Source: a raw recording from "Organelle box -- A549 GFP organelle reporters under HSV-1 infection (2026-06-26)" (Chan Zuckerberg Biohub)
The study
Live A549 human lung adenocarcinoma cells, each well carrying one GFP-tagged organelle marker, are left uninfected or given mCherry-tagged herpes simplex virus 1 (HSV-1) at MOI 3 and imaged on a spinning-disk confocal.

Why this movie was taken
It is one field of many in a collection pairing organelle reporters with infection; nobody chose it for what it shows. This field received virus. Four panels show the same field: top left, GFP-tagged G3BP1, a marker for stress granules (maximum projection, which may not span the cells' whole depth); top right, label-free phase reconstructed from brightfield, one plane; bottom left, the virus's mCherry, which fills infected cells, one plane; bottom right, Hoechst (DNA), one plane. Seven frames, at 0, 3, 6, 9, 12, 15 and 18 h after virus was added; 0.352 µm per pixel. Cells can move, divide or detach unseen between frames. Fluorescence is reduced in size and shown at gamma 0.7 with fixed contrast; the brightest parts can saturate. Bleaching, drift and focus are not corrected. Uninfected fields (well A5) share the layout.

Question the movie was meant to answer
Do the G3BP1 signal, cell shape, viral mCherry and DNA stain change over 18 h after virus is added, and if so when and in which cells?

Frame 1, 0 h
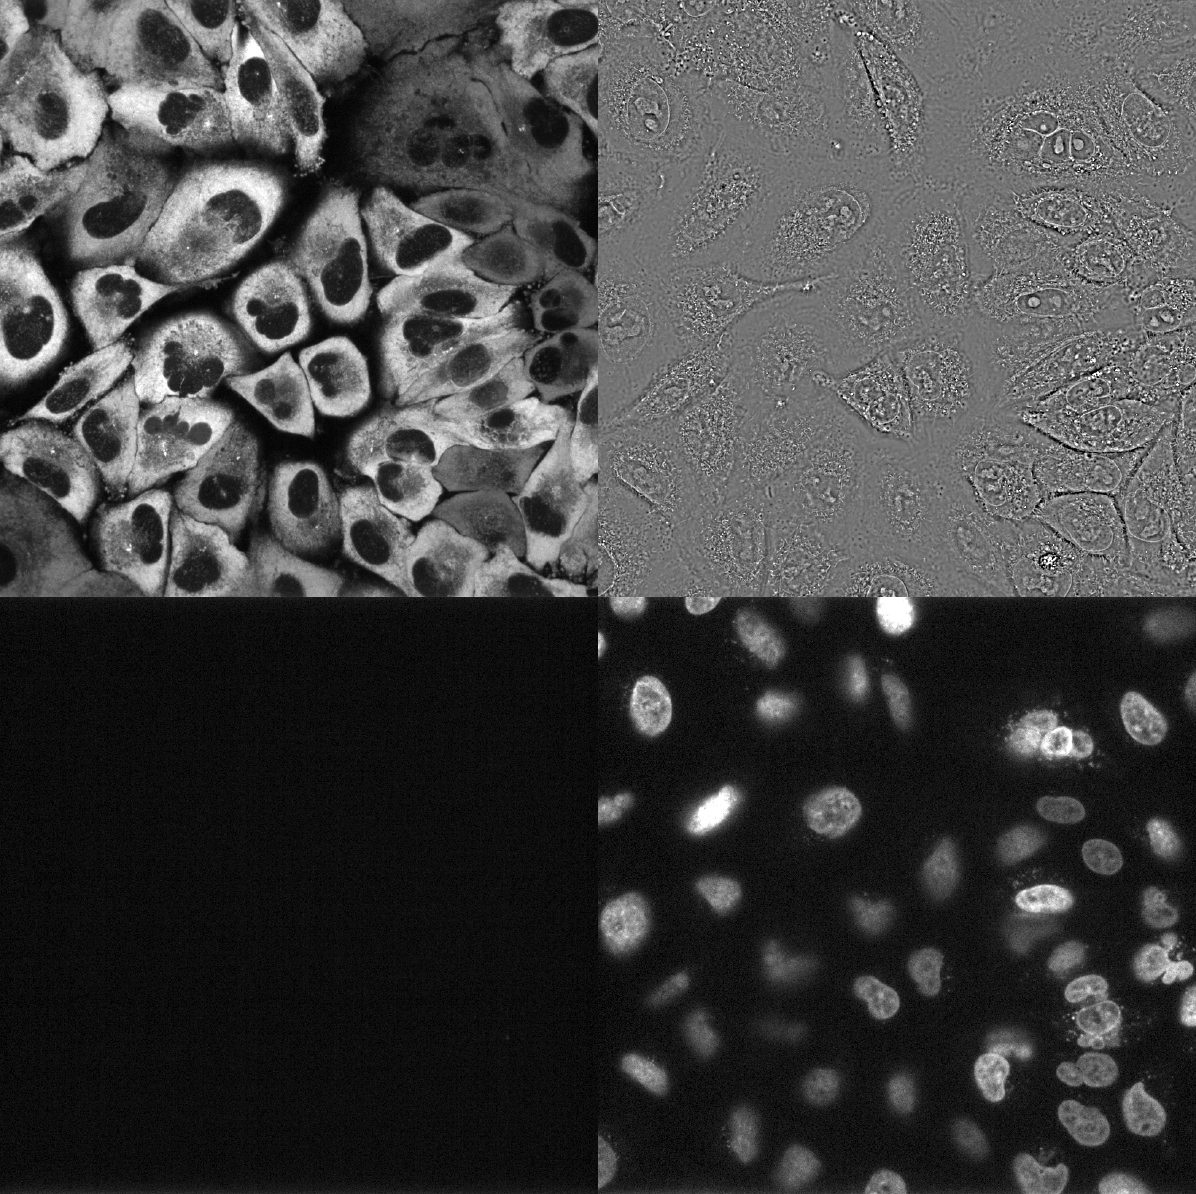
These A549 lung carcinoma cells are at rest with respect to stress granules. G3BP1 is an RNA-binding protein that normally stays dispersed in the cytosol. When translation initiation stalls, for example when the double-stranded RNA sensor PKR phosphorylates eIF2α, ribosome-free mRNAs accumulate and G3BP1 condenses with them into granules. HSV-1 enters, delivers its genome to the nucleus and replicates there. In other work it restrains this response: ICP34.5 reverses eIF2α phosphorylation, Us11 blocks PKR, and vhs degrades mRNA. The experiment therefore asks whether G3BP1 condenses, stays dispersed or is lost as infection proceeds, and in which cells.

For now G3BP1-GFP fills the cytoplasm smoothly and is largely excluded from nuclei. The few small bright specks beside some nuclei are too sparse to call a stress-granule response. Reporter level differs widely between neighbours, probably from uneven expression. No cell shows viral mCherry, as expected before viral genes have been expressed. The cells are spread and attached, with interphase chromatin, although Hoechst brightness partly reflects which nuclei lie in the focal plane. Many nuclei are already lobed or fragmented, and some cells hold several, so these abnormalities predate any viral effect and should not be credited to HSV-1 later.

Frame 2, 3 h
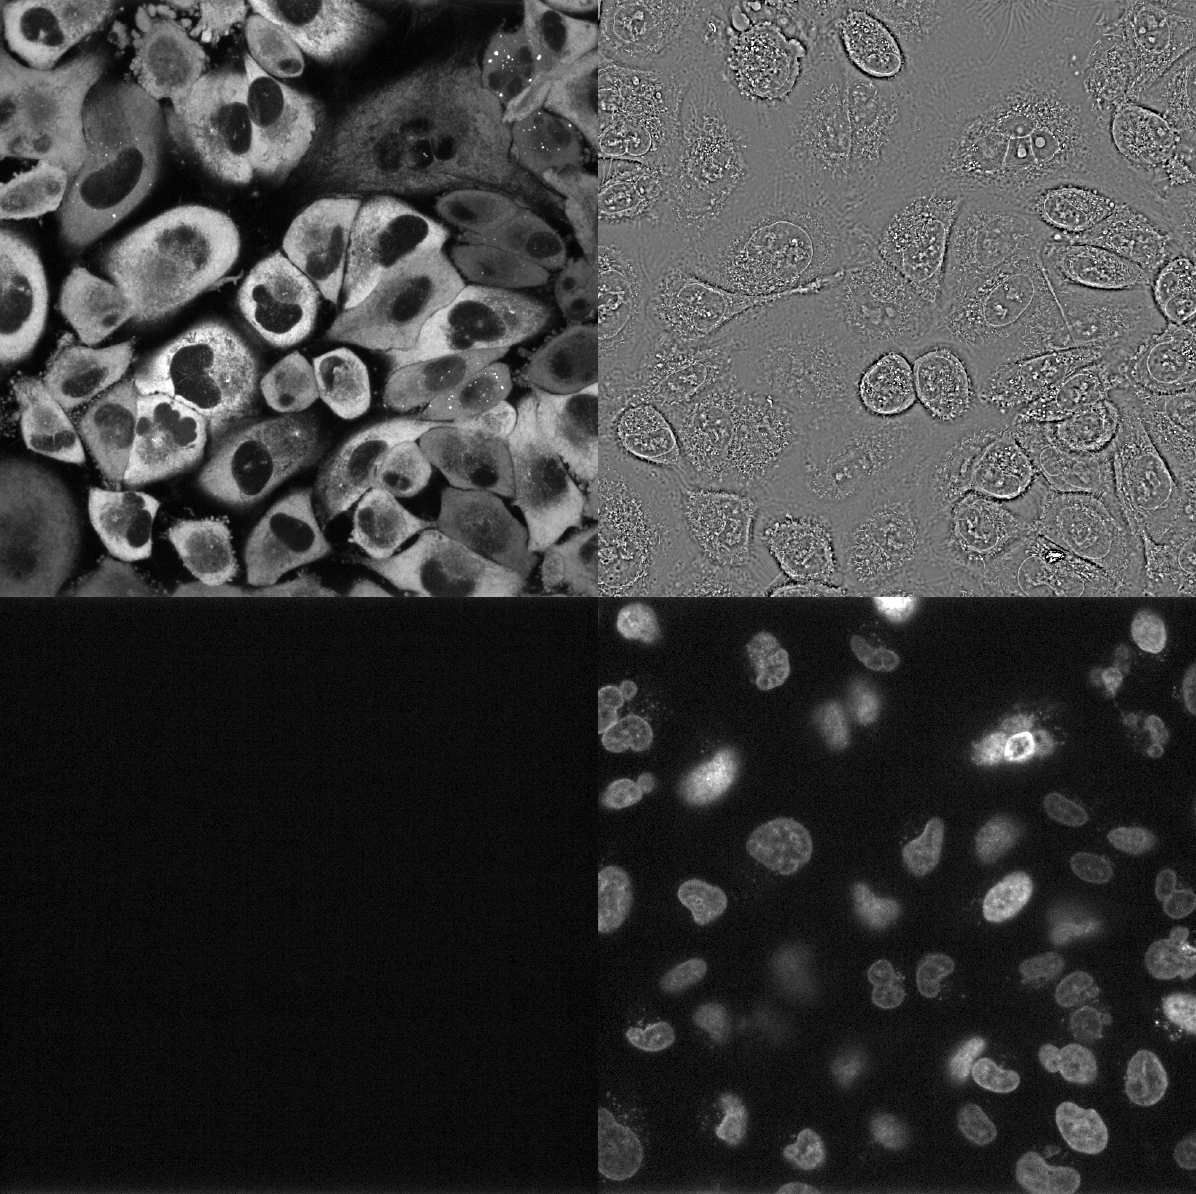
A few cells have begun to condense G3BP1, while most still keep it dispersed. Discrete bright G3BP1 foci now dot the cytoplasm of one cell near the upper right edge and one in the crowded right-hand cluster, with smaller, sparser foci in a few others, including the large cell at upper left. They look like stress granules, which would mean local stalling of translation initiation, but one time point cannot show whether they persist. No cell yet shows viral mCherry, so the foci cannot be assigned to infected cells. Uninfected fields over the same three hours show only lone perinuclear specks, which favours early viral sensing, although stress from adding the inoculum remains possible.

Many cells have also drawn in their margins, with sharper phase edges, wider gaps and beaded remnants around some borders. One near the top has rounded and blebs heavily, yet its chromatin is not condensed, which argues against mitosis or late apoptosis. Uninfected cells stay spread over this interval, so imaging alone does not explain the contraction; early viral effects on adhesion and the cytoskeleton are plausible. G3BP1 overlying some nuclei probably reflects thicker, rounded cells in projection.

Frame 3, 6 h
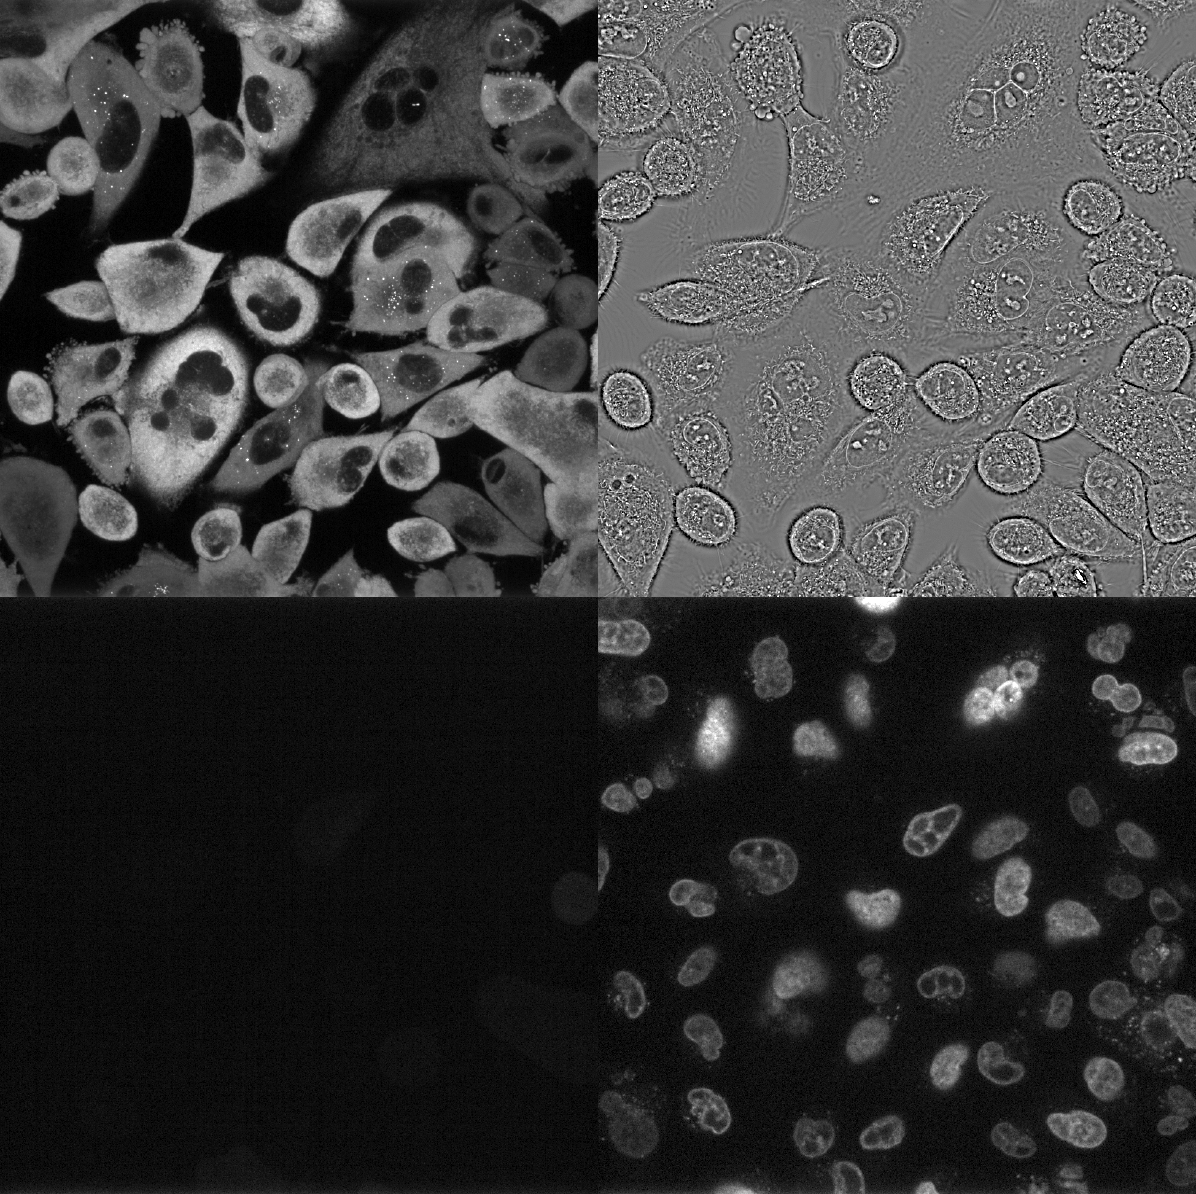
Viral gene expression is becoming detectable, and the stress response is spreading, but in different cells. Faint mCherry now fills a few cells, including the teardrop-shaped cell above centre, a rounded one right of centre and one at the right edge, and their G3BP1 stays smooth. Foci have multiplied in cells without detectable mCherry: the large upper-left cell keeps its foci and gains more, and several central and right-hand cells now show them. This fits stalled translation in early, restricted or bystander cells, with viral ICP34.5, Us11 and vhs perhaps preventing condensation where expression is further along. With so few faintly positive cells, it remains a correlation.

In several nuclei DNA now forms a rim and strands around dark spaces, probably host chromatin displaced by viral replication compartments. The teardrop cell shows this, but so do the angular cell left of centre and a small rounded cell near the centre, whose mCherry barely exceeds background. Nuclear remodelling thus appears before clear reporter signal, and lack of mCherry does not mean lack of infection. The upper-left cell and others with many foci still have evenly stained nuclei.

Many cells have contracted or rounded, well beyond those with mCherry. Left of centre, a sharp border between two G3BP1-rich cells is gone and one outline holds several nuclei, suggesting fusion, though overlap is possible.

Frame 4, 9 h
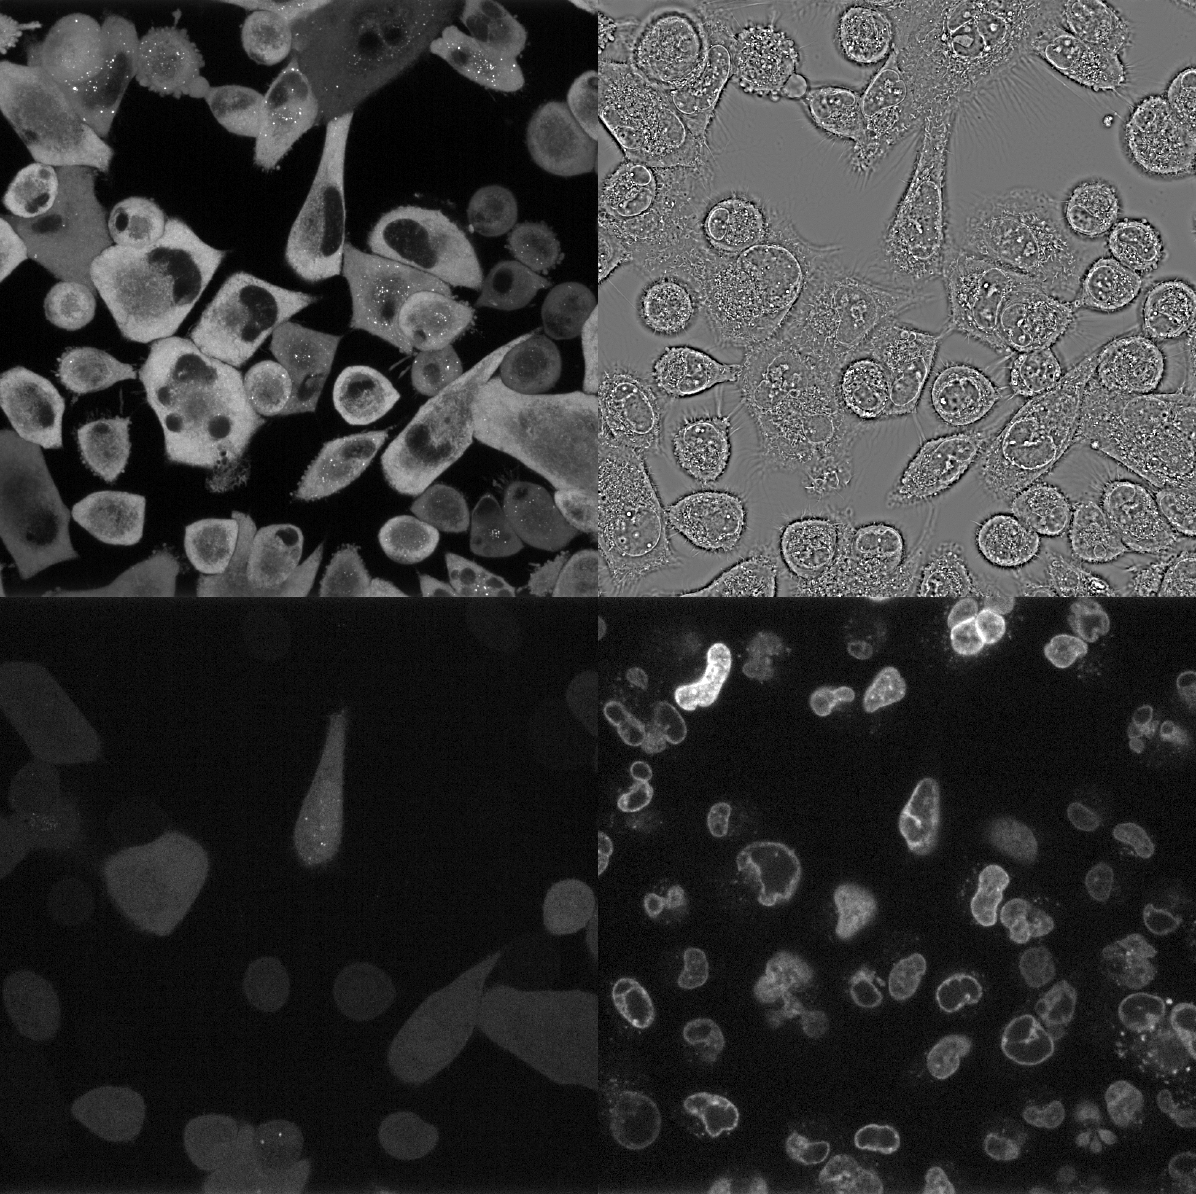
Viral gene expression has taken hold in a subset of cells, and the split with the stress response is sharper. About a third of the cell area now carries clear mCherry, including the elongating teardrop cell and the large angular cell left of centre. In nearly all mCherry-positive cells, G3BP1 stays dispersed. Clear foci instead mark cells with little or no detectable mCherry: the upper-left cell has kept them since 3 h, and two overlapping cells right of centre show many. This fits viral suppression of granules, although several mCherry-negative cells also remain smooth, so absence of mCherry alone does not predict condensation.

Many mCherry-positive nuclei have DNA pushed into a thin rim around a hollow interior, strikingly in the angular cell's enlarged nucleus. Expanding replication compartments are the probable cause, as chromatin marginalization is established for HSV-1 (PMC5378911).

The multinucleate cell left of centre still has one outline, evenly filled with G3BP1, around nuclei that two bordered cells held at 3 h. No border has reappeared, so fusion is now better supported than overlap. It still lacks detectable mCherry, so the movie does not show what drove the fusion.

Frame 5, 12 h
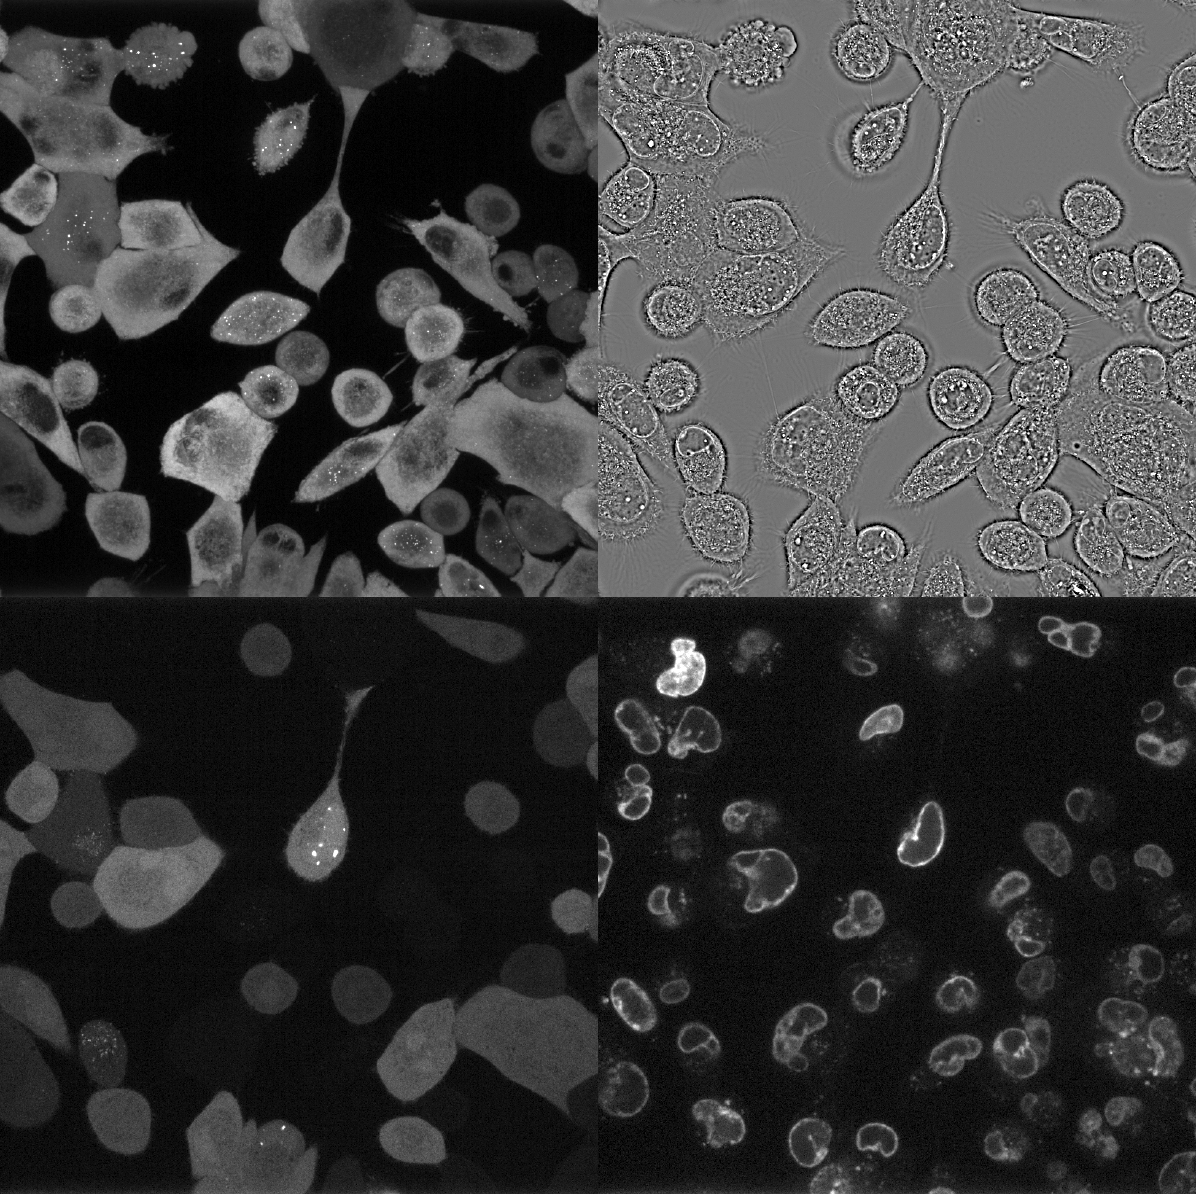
Infection is advancing, and viral expression no longer goes with smooth G3BP1 as cleanly as at 9 h. More cells now fill with mCherry, and several earlier positives are brighter. Yet foci have appeared in some positive cells that were smooth or only faintly specked at 9 h: the dim flat cell at left, the small rounded cell near the centre and an oval cell at lower right. Viral suppression of condensation is therefore incomplete, perhaps because PKR activation outpaces ICP34.5 and Us11 in some cells. The strongly positive teardrop and angular cells remain smooth, while a spindle-shaped cell with little mCherry has condensed many foci. In the two overlapping cells right of centre, now rounded, foci have thinned, so the response may be reversible, although their identity is uncertain.

The teardrop cell has drawn its tail into a thread, probably by retracting while still anchored. Its DNA remains at the nuclear rim, and most of its bright mCherry puncta lie inside that rim, in the DNA-poor interior. They are therefore mainly nuclear, perhaps reporter concentrated in or beside replication compartments, rather than cytoplasmic vesicles. Finer puncta over the dim flat cell's nucleus fit the same pattern.

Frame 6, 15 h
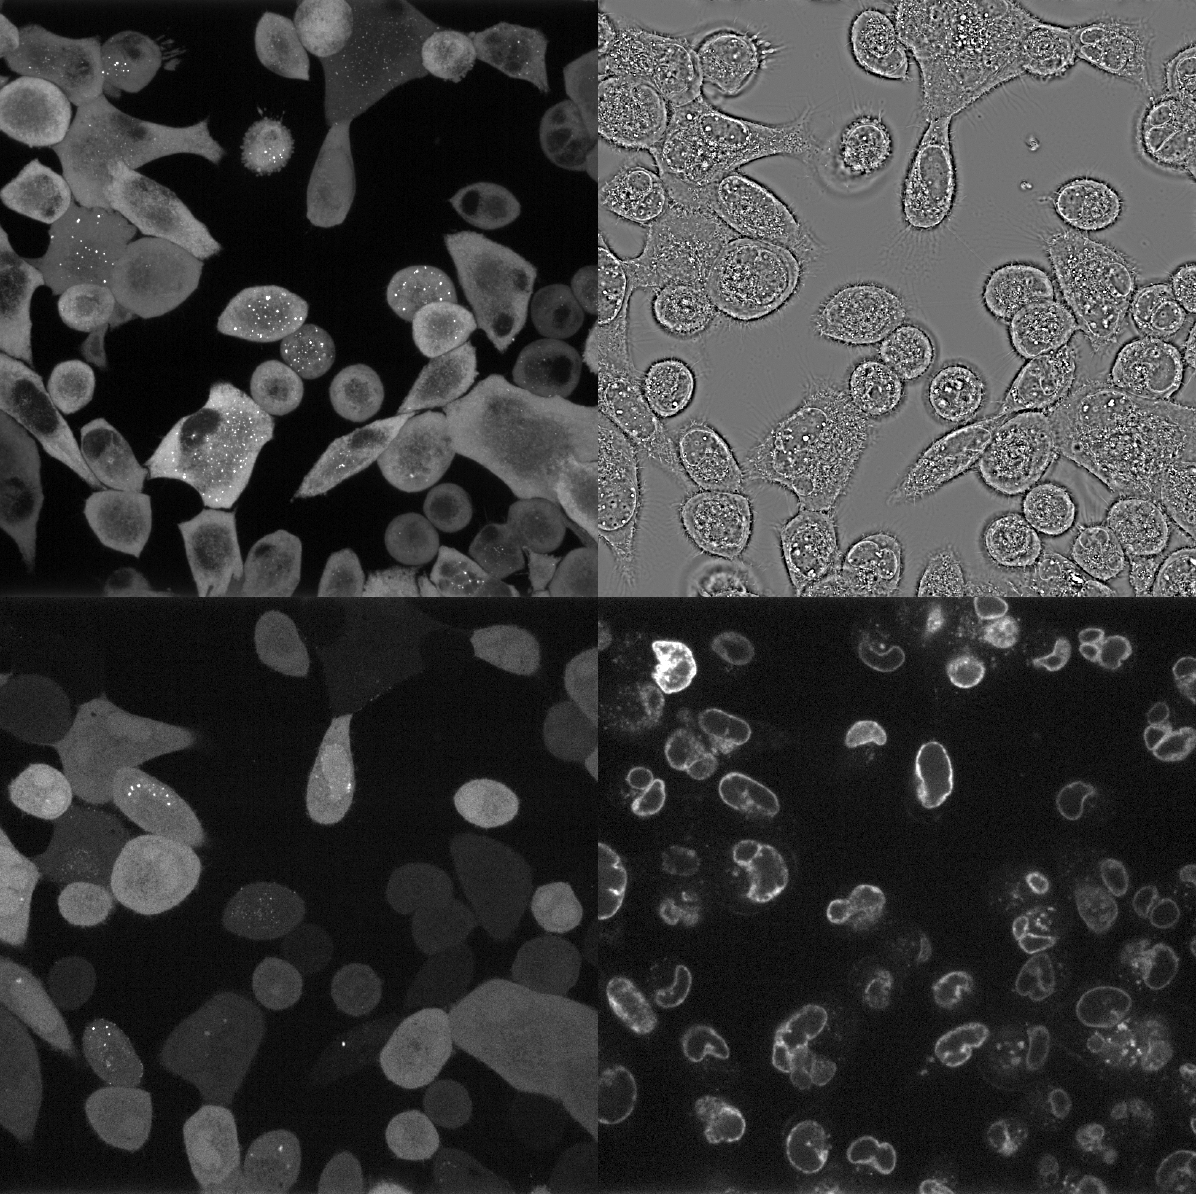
Cells now move both ways between dispersed and condensed G3BP1 as viral expression rises. The multinucleate cell below centre and the large cell at the top, both smooth and without clear mCherry at 12 h, now show mCherry and many G3BP1 foci; a small round cell near the centre does the same. In the multinucleate cell, DNA had already withdrawn into rims at 12 h, so condensation followed nuclear remodelling rather than marking the start of infection. Conversely, the small rounded cell near the centre has largely lost its foci while its mCherry rose only slightly, and the lower-right oval cell, if I track it correctly, has brightened and become smooth. Translation may stall in such cells until ICP34.5, Us11 and other viral antagonists accumulate and the granules dissolve. Not every cell follows this: the dim flat cell at left keeps its foci.

The thinning I noted in the overlapping pair did not last, since one again has prominent foci.

The angular cell has rounded, and the teardrop cell has shortened its tail toward the large cell. Both show dimmer G3BP1 while the multinucleate cell stays bright and uninfected fields keep their G3BP1 level, so bleaching alone is unlikely; viral host shutoff could contribute, as could the change of shape in projection.

